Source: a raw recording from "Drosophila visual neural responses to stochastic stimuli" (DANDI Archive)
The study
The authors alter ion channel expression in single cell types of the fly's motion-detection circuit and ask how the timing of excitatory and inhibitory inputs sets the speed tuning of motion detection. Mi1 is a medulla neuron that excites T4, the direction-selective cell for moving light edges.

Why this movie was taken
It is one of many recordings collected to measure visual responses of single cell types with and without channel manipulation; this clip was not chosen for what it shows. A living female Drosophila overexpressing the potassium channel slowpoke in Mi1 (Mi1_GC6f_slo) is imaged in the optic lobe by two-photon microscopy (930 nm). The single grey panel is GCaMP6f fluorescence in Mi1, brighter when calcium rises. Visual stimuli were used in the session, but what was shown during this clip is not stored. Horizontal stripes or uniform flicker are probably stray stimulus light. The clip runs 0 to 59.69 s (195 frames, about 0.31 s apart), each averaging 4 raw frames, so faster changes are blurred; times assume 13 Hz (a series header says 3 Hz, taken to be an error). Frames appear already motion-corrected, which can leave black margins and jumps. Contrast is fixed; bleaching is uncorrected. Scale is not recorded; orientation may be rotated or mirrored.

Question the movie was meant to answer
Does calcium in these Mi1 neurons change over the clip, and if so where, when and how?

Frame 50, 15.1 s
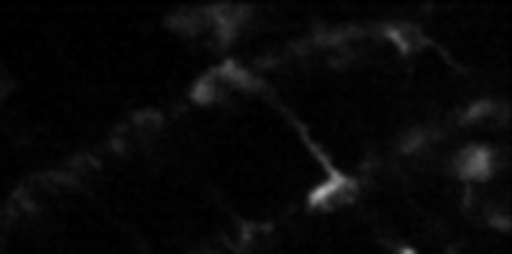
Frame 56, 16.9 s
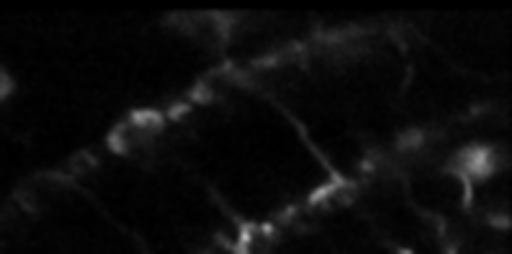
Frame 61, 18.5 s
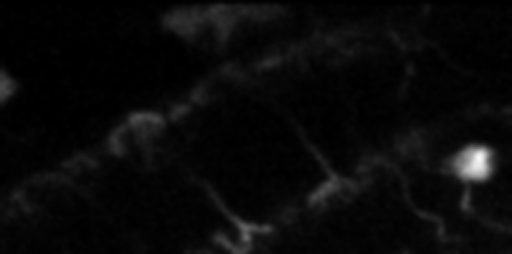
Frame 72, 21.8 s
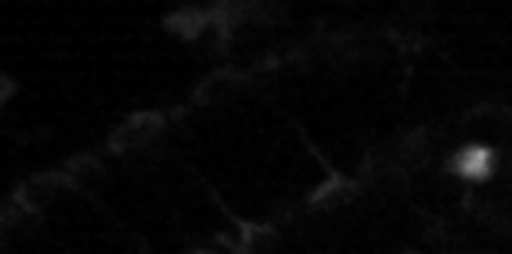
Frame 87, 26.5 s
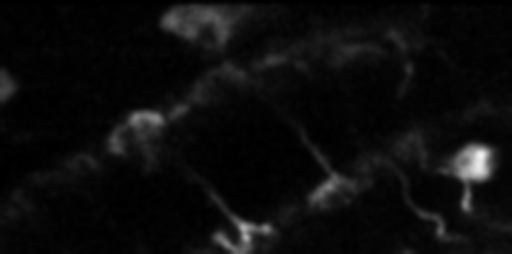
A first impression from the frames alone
The neighbour's solo responses may be phase-locked, leading the first column by 1 to 2 s. In the frames, the neighbour fires while the first column is dim at about 14.8-15.1, 24.3, 33.8 and 54.8 s. The first column then rises at about 16.3, 25.8, 35.4 and 56.6 s, a lead of roughly 1.2 to 1.8 s each time. The summary treated these events as firing in the quiet half of the cycle, but the repeated order suggests they belong to it. Two cycles fail: the columns rise together near 46.5 s, and the neighbour is quiet just before 6.5 s. Inference: a slowly moving or repeating patterned stimulus could cross the two receptive fields in turn, or the neighbour could have a different sign or surround. The neighbour has many other peaks, so chance order remains possible.

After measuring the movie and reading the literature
Neighbour's lead of 1-2 s not shown consistent
In one fly, a visual neuron lit up 1 to 2 seconds before its neighbour in 4 of 6 stimulus cycles, but over all their flashes neither cell reliably came first, and the early flashes fell in pauses when the screen light seemed steady.

Mi1 neurons relay light increments column by column to motion-detecting T4 cells. The first reader saw one Mi1 column (B) light up alone 1-2 s before its neighbour (A) and suggested that a pattern crosses their receptive fields in turn. Two decisive tests cannot be run here: comparison with the stored stimulus and recording in darkness.

What is seen. In 4 of 6 cycles B's whole cell brightens while A stays dim, and A follows after about 1.5-1.85 s. In the other two they rise nearly together. Saturated pixels lie only in an unrelated soma, and averaging (0.31 s steps) cannot create such a lag.

What goes against the claim. Counting all rises paired within 3 s, B is first in 4, A first in 4 and neither in 2; at a lower threshold 8, 7 and 4. The correlation peaks at zero lag; level asymmetry is not significant (p=0.12-0.25; 0.52 after removing the mean cycle). Random pause events match the clustering of lags in 12% of draws. On the other side, the window fixed after seeing the data gives p=0.009, and the derivative asymmetry gives 0.036-0.065. With one pair and six cycles a weak preference remains possible.

A partial stimulus readout helps. In a cell-free corner, stray light fluctuates three times more in 5 s epochs every 9.9 s (fit 0.55; shuffle maximum 0.29). Five of A's six rises fall within 0.55 s of an epoch start; the sixth is 0.75 s early (p 0.02-0.035). B's rises are spread: 6 of 11 in pauses. None of the six has flicker-like stray light, though one follows a drop at flicker end.

Inference. A mainly follows the stimulus clock, and B adds irregular events whose cause is untested. Frame jumps are larger than typical at four of six B pause events, so movement or arousal could contribute, though changing brightness may bias that estimate. A local pattern invisible in mean stray light is not excluded.

Pause rises were scarce in the single control movie and common in slowpoke and Shaker-DN flies, but the count depends on normalisation (2 of 10 control units). No genotype claim is made.

The nearest paper opened, PMC13211874, already shows Mi1 following light onset. The source paper could not be opened, so whether it describes pause firing is unchecked.

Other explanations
1. A slow or repeating pattern crosses the two receptive fields in turn (about 8%). For: B-then-A in 4 of 6 cycles. Against: quiet stray light at B's events; order absent or reversed in other pairs; unit M_fg keeps no order with B (together 14.8 s, alone 22.8 s, ahead 33 s, silent 54.8 s). Not excluded: a small local pattern that leaves mean stray light unchanged. Missing test: receptive-field mapping.

2. B has an OFF, delayed or surround response to flicker end or grey (about 9%). For: 6 B rises in pauses; the 31.6 s event follows a stray-light drop. Against: delays after flicker end are 0.35-3.7 s and some pauses lack an event; B rises with A at 2 clear onsets, arguing for the same sign.

3. B's activity raises the chance that A fires (about 3%). Against: residual asymmetry p=0.52.

4. Movement or arousal triggers B (about 3% as a full account). For: larger frame jumps at 4 of 6 events. Against: A dim in the same frames.

5. Processing artefact (about 2%). Saturated pixels all lie in the bright right soma, none in A or B. Single-plane excerpt; four-frame averaging gives 0.31 s steps, which blurs order below one frame but cannot create a 1.5 s lag. Smoothing and fixed contrast cannot either. Motion correction leaves about 2 px residuals by whole-image estimate (maximum 1.8 px from median; frame-to-frame up to 3.3 px), too small to brighten a whole cell. Choosing a 60 s excerpt leaves only six cycles and could itself yield a chance order.

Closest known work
Nearest opened: PMC13211874 (passages). GCaMP6f in Mi1: rise at full-field light onset, decay to plateau, return to baseline at offset; fast ON/slow OFF receptive field from ternary noise bars. Same: Mi1 follows light epochs, as A does. Differs: no column-by-column order or pause firing in the passages read; no slowpoke overexpression.

PMC8891015 (passages opened): patch-clamp of Mi1 with binary white noise, positive correlation with luminance. Same: ON sign. Differs: single-cell electrophysiology, no paired columns.

PMC9474608 (source): could not be opened. PMC10168698 (not opened; opening seen): brain-wide calcium changes with walking, a possible cause of stimulus-independent events; nothing about Mi1 in the opening.

Left as new: at most, that one column fires large events in apparent pauses; the ordered lead is not left.

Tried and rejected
- Shift test of the +1.5 s correlation: significant, rejected as evidence for a lead because lag 0 is at least as large and asymmetry is not significant in level traces.
- Stray-light clock from all dark pixels: correlated 0.46 with cells, so redone in a cell-free corner.
- Row stripe amplitude: weak on/off difference.
- Fraction of NMF signal in pauses: dominated by baseline; replaced by rise counts, which depend on threshold and normalisation.
- 'Major onset' detector placed onsets too early; dropped.
- Population response vs stray clock in other movies: p 0.036 (ShDN), 0.06 (control), 0.14 (slo), 0.18 (sloRNAi), so not used as proof.
- Corrected from the first version: A's third rise is -0.2 s, not 0.0, from the clock.

